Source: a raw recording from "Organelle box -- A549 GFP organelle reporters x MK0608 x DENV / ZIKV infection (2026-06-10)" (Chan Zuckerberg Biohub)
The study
Live human A549 lung adenocarcinoma cells carrying a GFP organelle marker and an mCherry virus reporter were imaged with or without dengue or Zika virus, and with MK-0608 (an inhibitor of viral genome replication) or its solvent DMSO.

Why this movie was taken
It is one field of the uninfected arm given 30 µM MK-0608 (well 010), for comparison with uninfected DMSO, dengue plus DMSO and dengue plus MK-0608 wells. Top left: GFP-SEC61B (endoplasmic reticulum), a maximum projection that may not span the whole cell depth. Top right: label-free phase, one plane. Bottom left: mCherry pAL40, a dengue infection sensor; from general knowledge, such sensors are anchored in the endoplasmic reticulum and move into the nucleus once cut by viral protease. Bottom right: merge, GFP green, mCherry magenta. Spinning-disk confocal, 0.352 µm per pixel; fixed contrast, gamma 0.7, bright parts may saturate. Only four frames, at 0, 6, 12 and 18 h after the first; time of drug addition is not given. Cells can move, divide or detach unseen between frames. Bleaching, drift and focus are uncorrected. Nobody chose this field for what it shows.

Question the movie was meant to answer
In uninfected cells with MK-0608, do the ER marker, the sensor's distribution, or cell shape and number change over 18 h, and if so, how?

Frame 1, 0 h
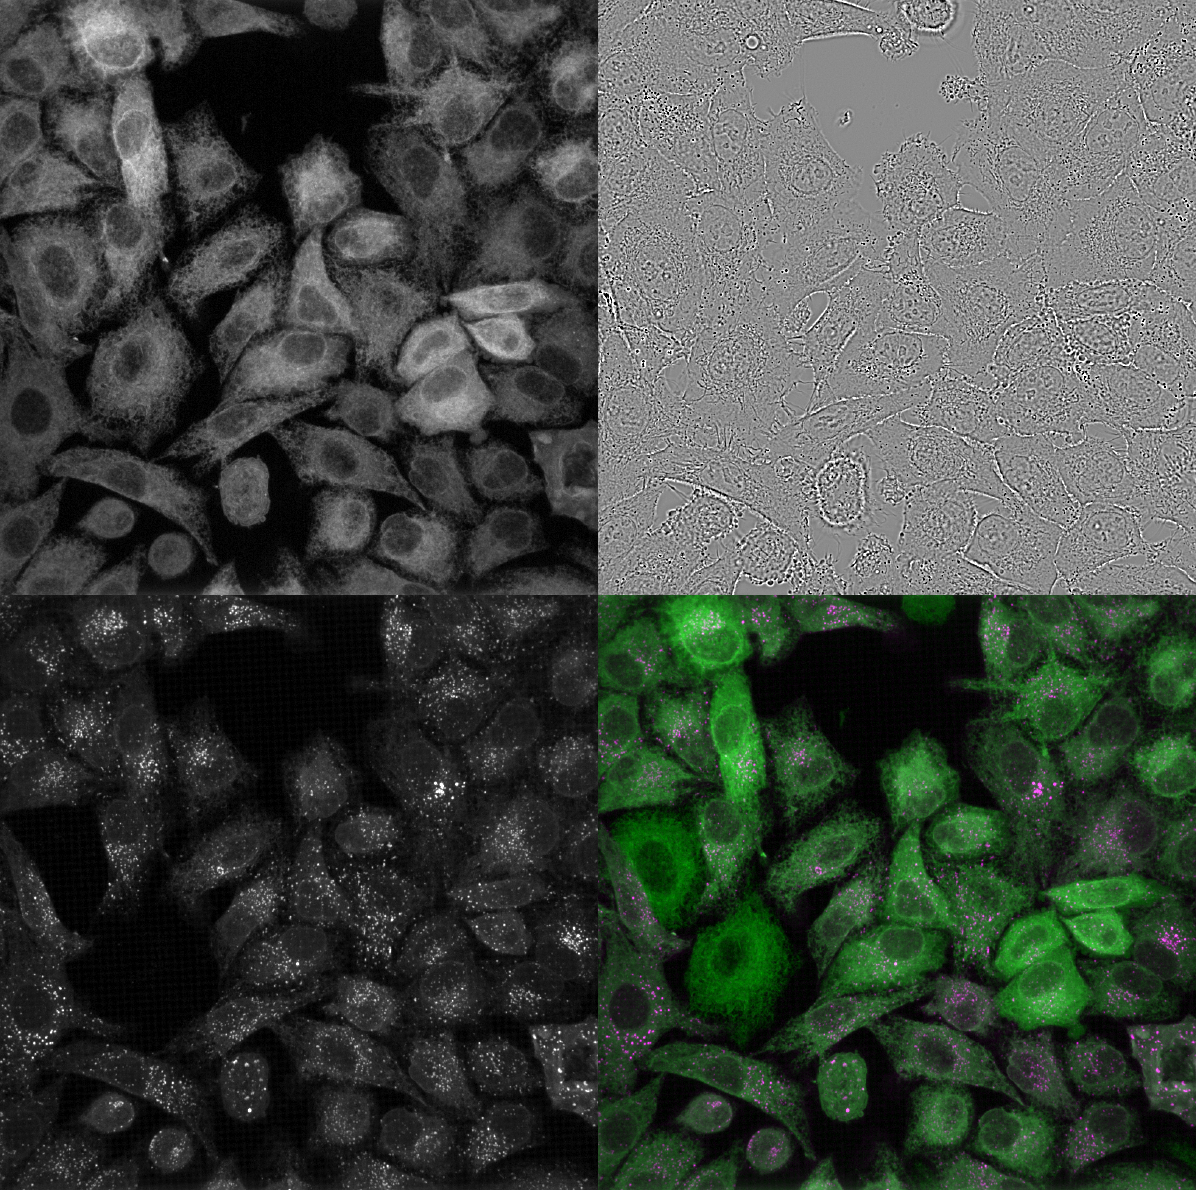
These A549 cells are uninfected, so neither viral replication nor viral protease should be at work, and the field tests what MK-0608 or time alone does to them. MK-0608 is a nucleoside analogue known to block the viral RNA polymerase (PMC4862633). SEC61B belongs to the ER's protein-translocation channel, so its GFP tag outlines the membrane network where secretory proteins are made and where flaviviruses build replication sites. Uncut sensor should stay out of the nucleus.

At this first time point, which may already follow drug addition, the cells form a well-spread layer with one large gap and several smaller ones. Their ER is a fine peripheral mesh, denser around the nucleus and continuous with a nuclear-envelope rim; GFP levels differ widely between neighbours, probably from unequal reporter expression. The sensor gives a weak cytoplasmic and nuclear-rim signal plus many puncta, often clustered beside the nucleus. Nuclei are mostly darker than cytoplasm, as expected without cleavage. The puncta are probably lysosomes, where mCherry stays fluorescent (PMC3931630), though sensor aggregates are possible. Two large cells at the left, and a rounded cell at the upper edge of the gap, have ER marker but almost no sensor, so they could not report cleavage.

That rounded cell and an oval one low in the field are ringed by a strong phase edge, and ER marker crosses them with no clear nuclear hole, so both may be in mitosis. Of two smaller compact cells low in the field, at least one keeps a nuclear outline and may be newly divided or loosely attached; this frame alone cannot decide.

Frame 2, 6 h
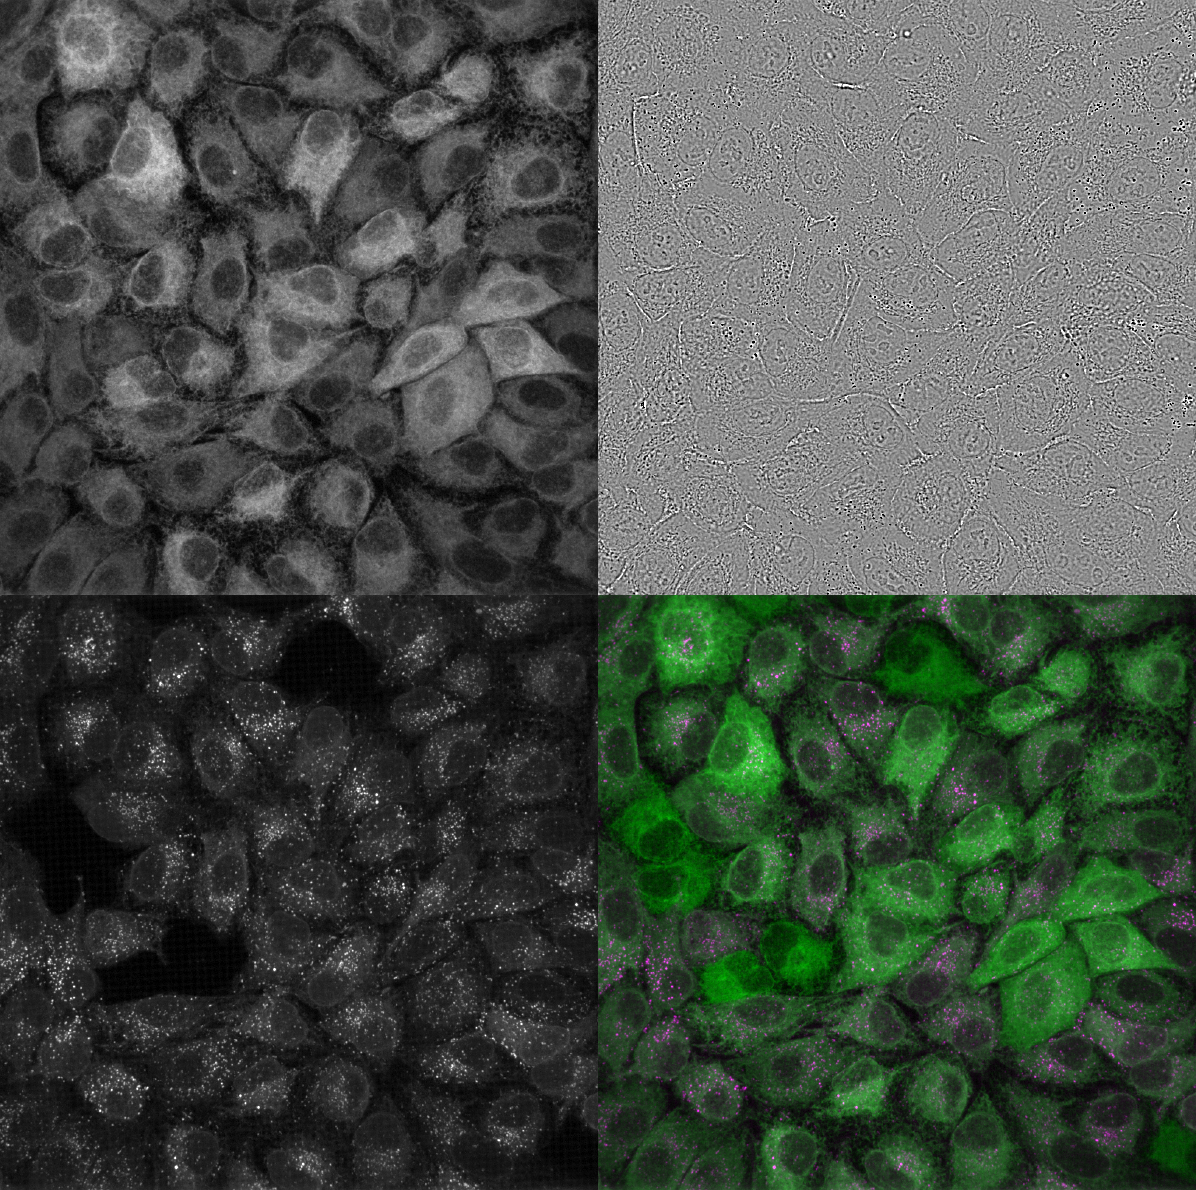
The uninfected layer closes up and appears to keep proliferating under MK-0608. The large upper gap is now covered by spread cells, the area without visible ER marker falls from about 17% to about 1% of the field, and a count by eye rises from roughly 58 to 73 cells. Where the two large sensor-negative cells stood, there are now two pairs of smaller sensor-negative cells. Each was probably a division, with both daughters inheriting the lack of sensor, though mitosis itself fell between frames and migration could contribute. A sensor-negative cell now in the former gap may be the rounded one previously at its upper edge, flattened and moved inward. A second sensor-negative cell lies just above it at the field edge, so the two may instead be daughters of that rounded cell.

The compact cells low in the field are no longer rounded there; respreading, after division or attachment, is more likely than wholesale loss, but they cannot be traced. The four cells with high ER marker on the right remain neighbours and have spread.

SEC61B still marks a peripheral mesh and intact nuclear rims. The sensor stays punctate, with mostly dark nuclei, as expected without protease. Nothing here suggests overt toxicity, but a subtle slowing of growth needs the DMSO comparison.

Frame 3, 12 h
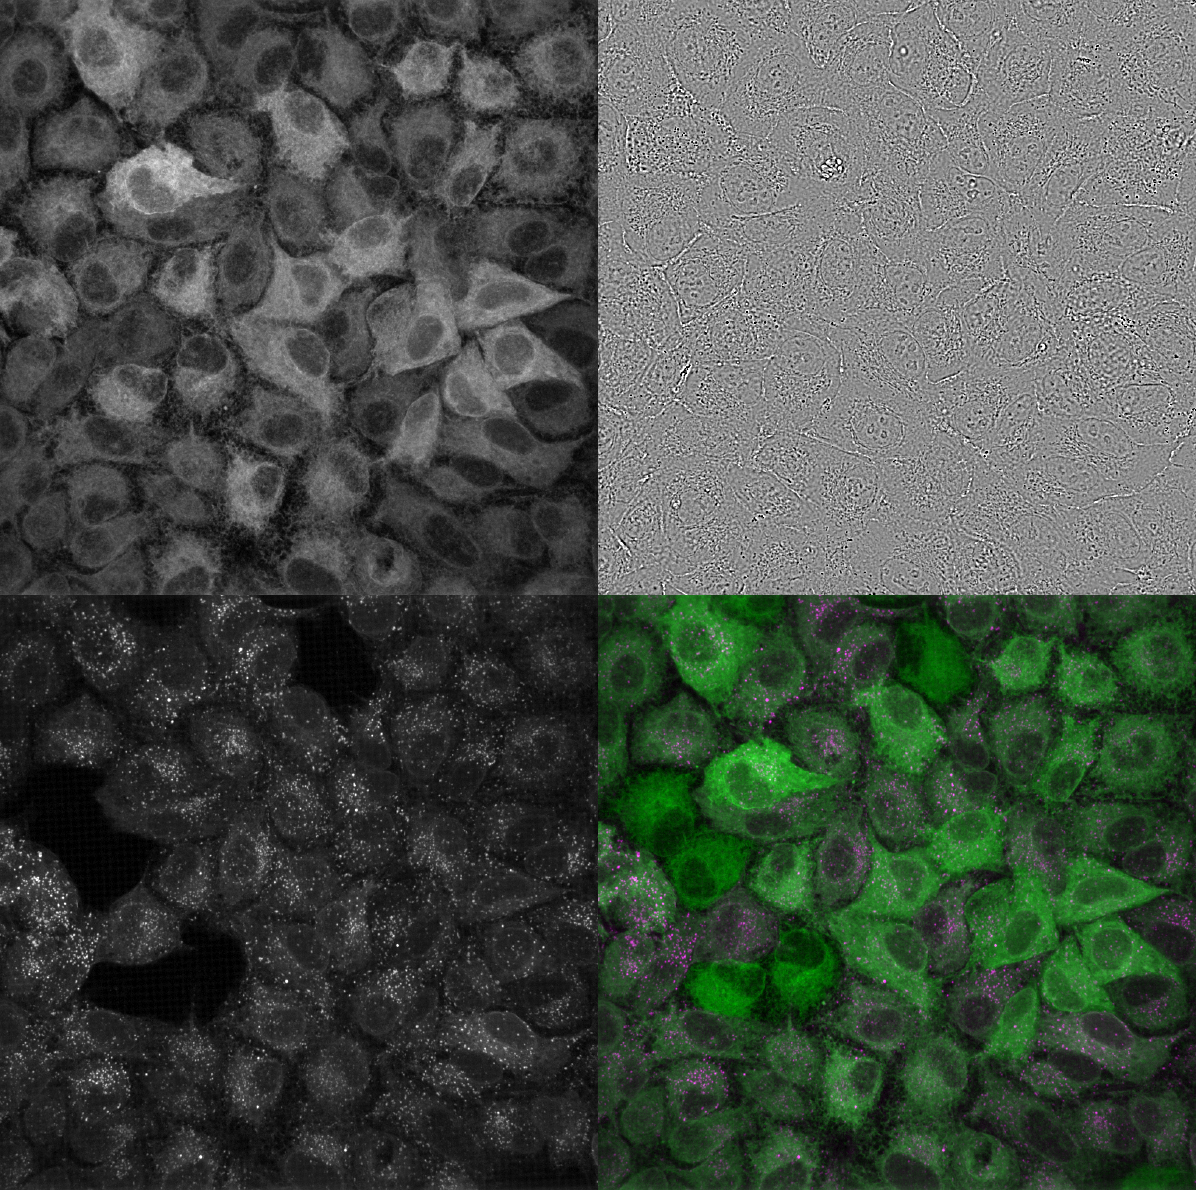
The uninfected layer, already closed at 6 h, goes on rearranging and probably dividing under MK-0608. In the high-ER group on the right, the largest cell at 6 h is replaced by two smaller, similarly bright cells. A division between frames is the likeliest explanation, although a neighbour could have moved in. Near the lower edge, a rounded cell has a dark, irregular slot that excludes both ER marker and sensor, ringed by bright ER; this is probably condensed chromosomes in a mitotic cell, though a vacuole is possible. If so, the drug has not stopped the cell cycle. In other work, related 2'-C-methyl nucleosides inhibited mitochondrial RNA polymerase in cells while nuclear RNA polymerase II stayed largely resistant (PMC3499576); nothing here reports mitochondria, and this field cannot show whether the division rate is normal.

Both sensor-negative pairs persist as pairs without regaining sensor, which supports a stable lack of reporter rather than passing loss. The cell with the brightest ER marker has moved and drawn out a pointed process, so cells still migrate in the crowded layer.

SEC61B keeps its mesh and nuclear rims, and sensor-positive nuclei remain mostly dark. A coarsely punctate, rounder cell at the left edge may be one already there at 6 h or a newcomer. One vesicle cluster in phase coincides with small holes in a rounded cell's ER beside its gathered sensor puncta, so it is more likely vacuoles in that cell than debris; it is isolated, and not evidence of widespread toxicity.

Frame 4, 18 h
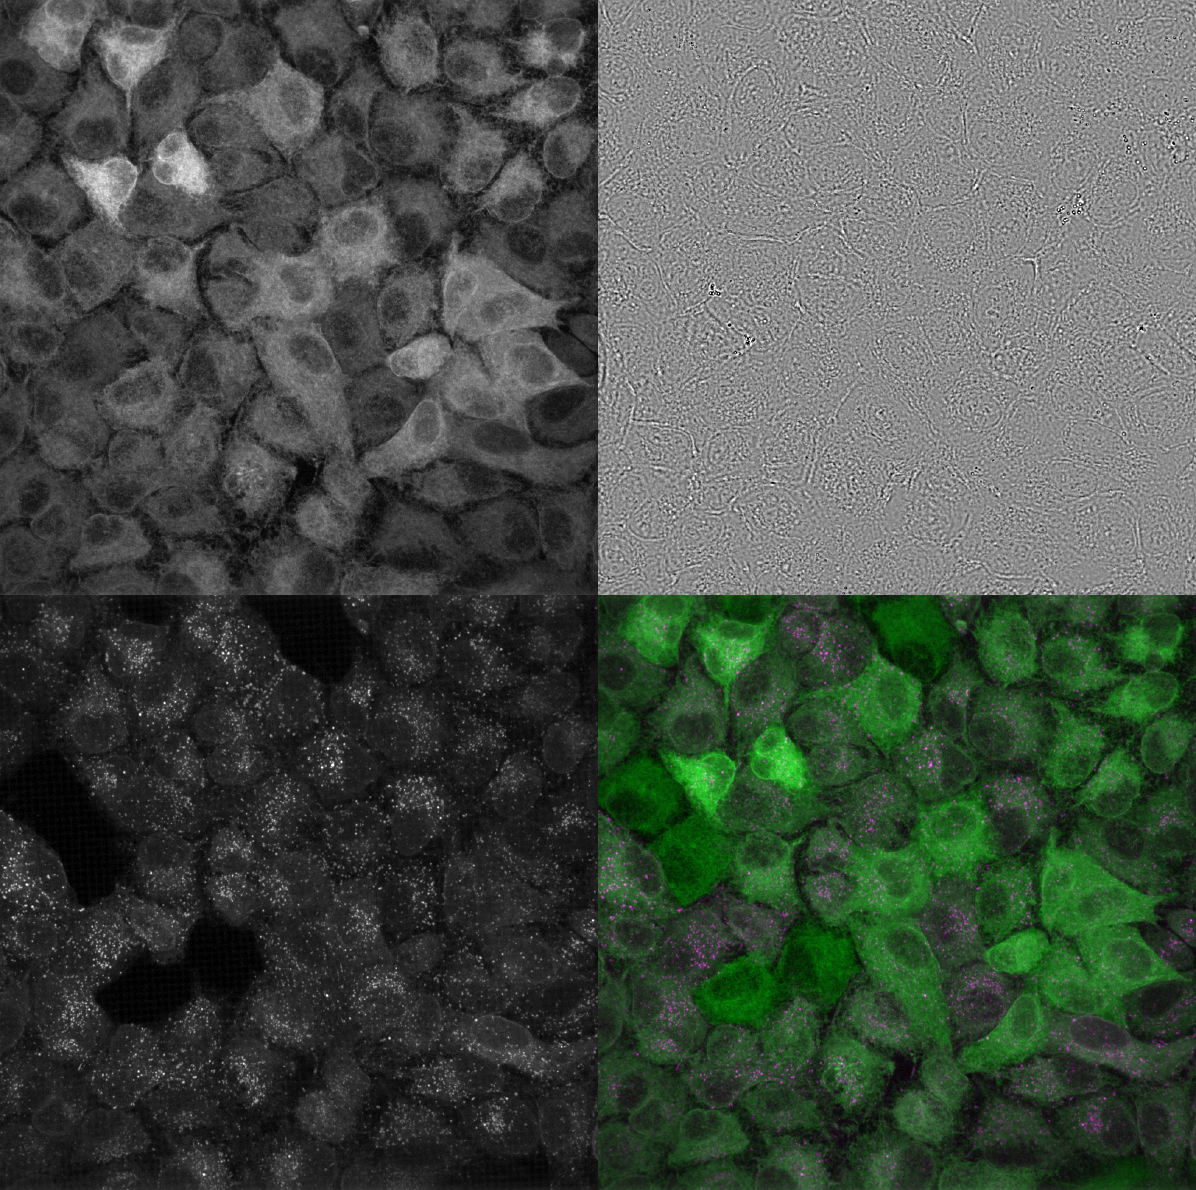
The uninfected cells are still dividing and migrating in a packed layer after 18 h of imaging under MK-0608; a count by eye rises from roughly 78 to 88. The cell with the brightest ER marker at 12 h is replaced by two smaller cells of similarly high ER signal, and a sensor-positive cell near the centre gives way to two close neighbours, each with its own puncta. Low in the field, another single cell gives way to a compact pair with matching ER and fine puncta. These are probably divisions whose daughters shared ER and puncta, although mitosis was not seen. Completed divisions would argue against a complete block of host DNA synthesis, but cannot exclude slowing.

The high-ER group now shows six nuclei rather than five, so one of its cells probably divided too. Its one compact cell may be a new daughter, or a cell that is squeezed, rounding before mitosis or stressed. A few of the brightest cells show two or more rimmed nuclear outlines, either lobed or multiple nuclei. The sensor-negative pairs persist.

SEC61B keeps its mesh and nuclear rims, and sensor-positive nuclei remain largely dark, so this field shows no cleavage-like relocation. Two smaller adjacent cells now sit where the vesicle-bearing cell was, so it may have divided. Its vesicles are no longer visible, but phase is softer across the whole field, probably from focus, so their loss is uncertain. Overall, crowding and division changed cell shape and number; attributing any part to the drug needs the DMSO wells.

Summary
Uninfected A549 cells under MK-0608 closed and crowded their layer, probably by spreading, dividing and moving, while the ER and sensor kept their basic arrangement. SEC61B marks the ER membranes where secretory proteins are made; the mCherry sensor is expected to reach the nucleus only after viral protease cuts it.

At 0 h the layer had open gaps and a few rounded cells, two of them possibly in mitosis. By 6 h the upper gap was covered, and two large sensor-negative cells had apparently become two pairs. By 12 h the largest high-ER cell had given way to two similar cells, and one rounded cell had a chromosome-like slot in its ER. By 18 h the brightest-ER cell and several others had given way to pairs. These are probable divisions; no cell was followed through mitosis. If they are real, MK-0608 did not block the cell cycle outright. Related nucleosides can inhibit mitochondrial RNA polymerase (PMC3499576), which this movie does not report.

ER mesh and nuclear rims persisted at all four times. Sensor stayed mainly in cytoplasmic puncta, with nuclei mostly dark, as expected without viral protease.

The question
Partly answered. Across all four frames, the ER marker shows no gross collapse or reorganisation, and the sensor shows no clear nuclear relocation. In a dengue plus DMSO field, by contrast, many nuclei fill with sensor and ER gathers in bright perinuclear masses by 12 to 18 h, so such changes would be visible here. Counted by eye, cells in the field rise from roughly 58 to 73, 78 and 88 (uncertain by several cells). Division probably contributes, but cells entering the field may too. One compact high-ER cell at 18 h is ambiguous; widespread rounding or loss is absent.

Two uninfected DMSO fields from one other well also crowd, with the same ER mesh, mostly dark nuclei, abundant puncta and some lobed nuclei, so no gross drug effect is apparent. The brightest puncta dim by about a fifth to a third over 18 h with drug or DMSO, which bleaching, focus or dilution by growth could explain. With no pre-drug frame, one well per condition and unmatched starting densities, a small change in marker level or a slowing of growth cannot be excluded.

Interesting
1. The two neighbouring sensor-negative cells seem to divide within the same 6 h, and none of their four apparent daughters visibly divides again by 18 h. They may be sisters sharing inherited cycle timing. Confidence is moderate for the divisions and low for kinship. Imaging every 10 minutes with a cell-cycle reporter would test it.

2. Those pairs stay sensor-negative through 18 h, suggesting heritable silencing or loss of the sensor gene. Sensor-negative cells also appear in a DMSO field, so the drug is not needed for the lack. Confidence is fairly high that it is stable over this period, low on the cause. Sorting these cells, measuring transgene copies by PCR and trying to reactivate expression with chromatin inhibitors would separate the two. Such cells would be blind spots for infection scoring.

3. Sensor puncta are abundant without virus and similarly numerous in DMSO fields, so neither infection nor drug is needed to make them. They may reflect lysosomal turnover of the sensor, since mCherry stays fluorescent in lysosomes (PMC3931630), or aggregates; confidence in their identity is low. LysoTracker or LAMP1 labelling and bafilomycin treatment would identify them.

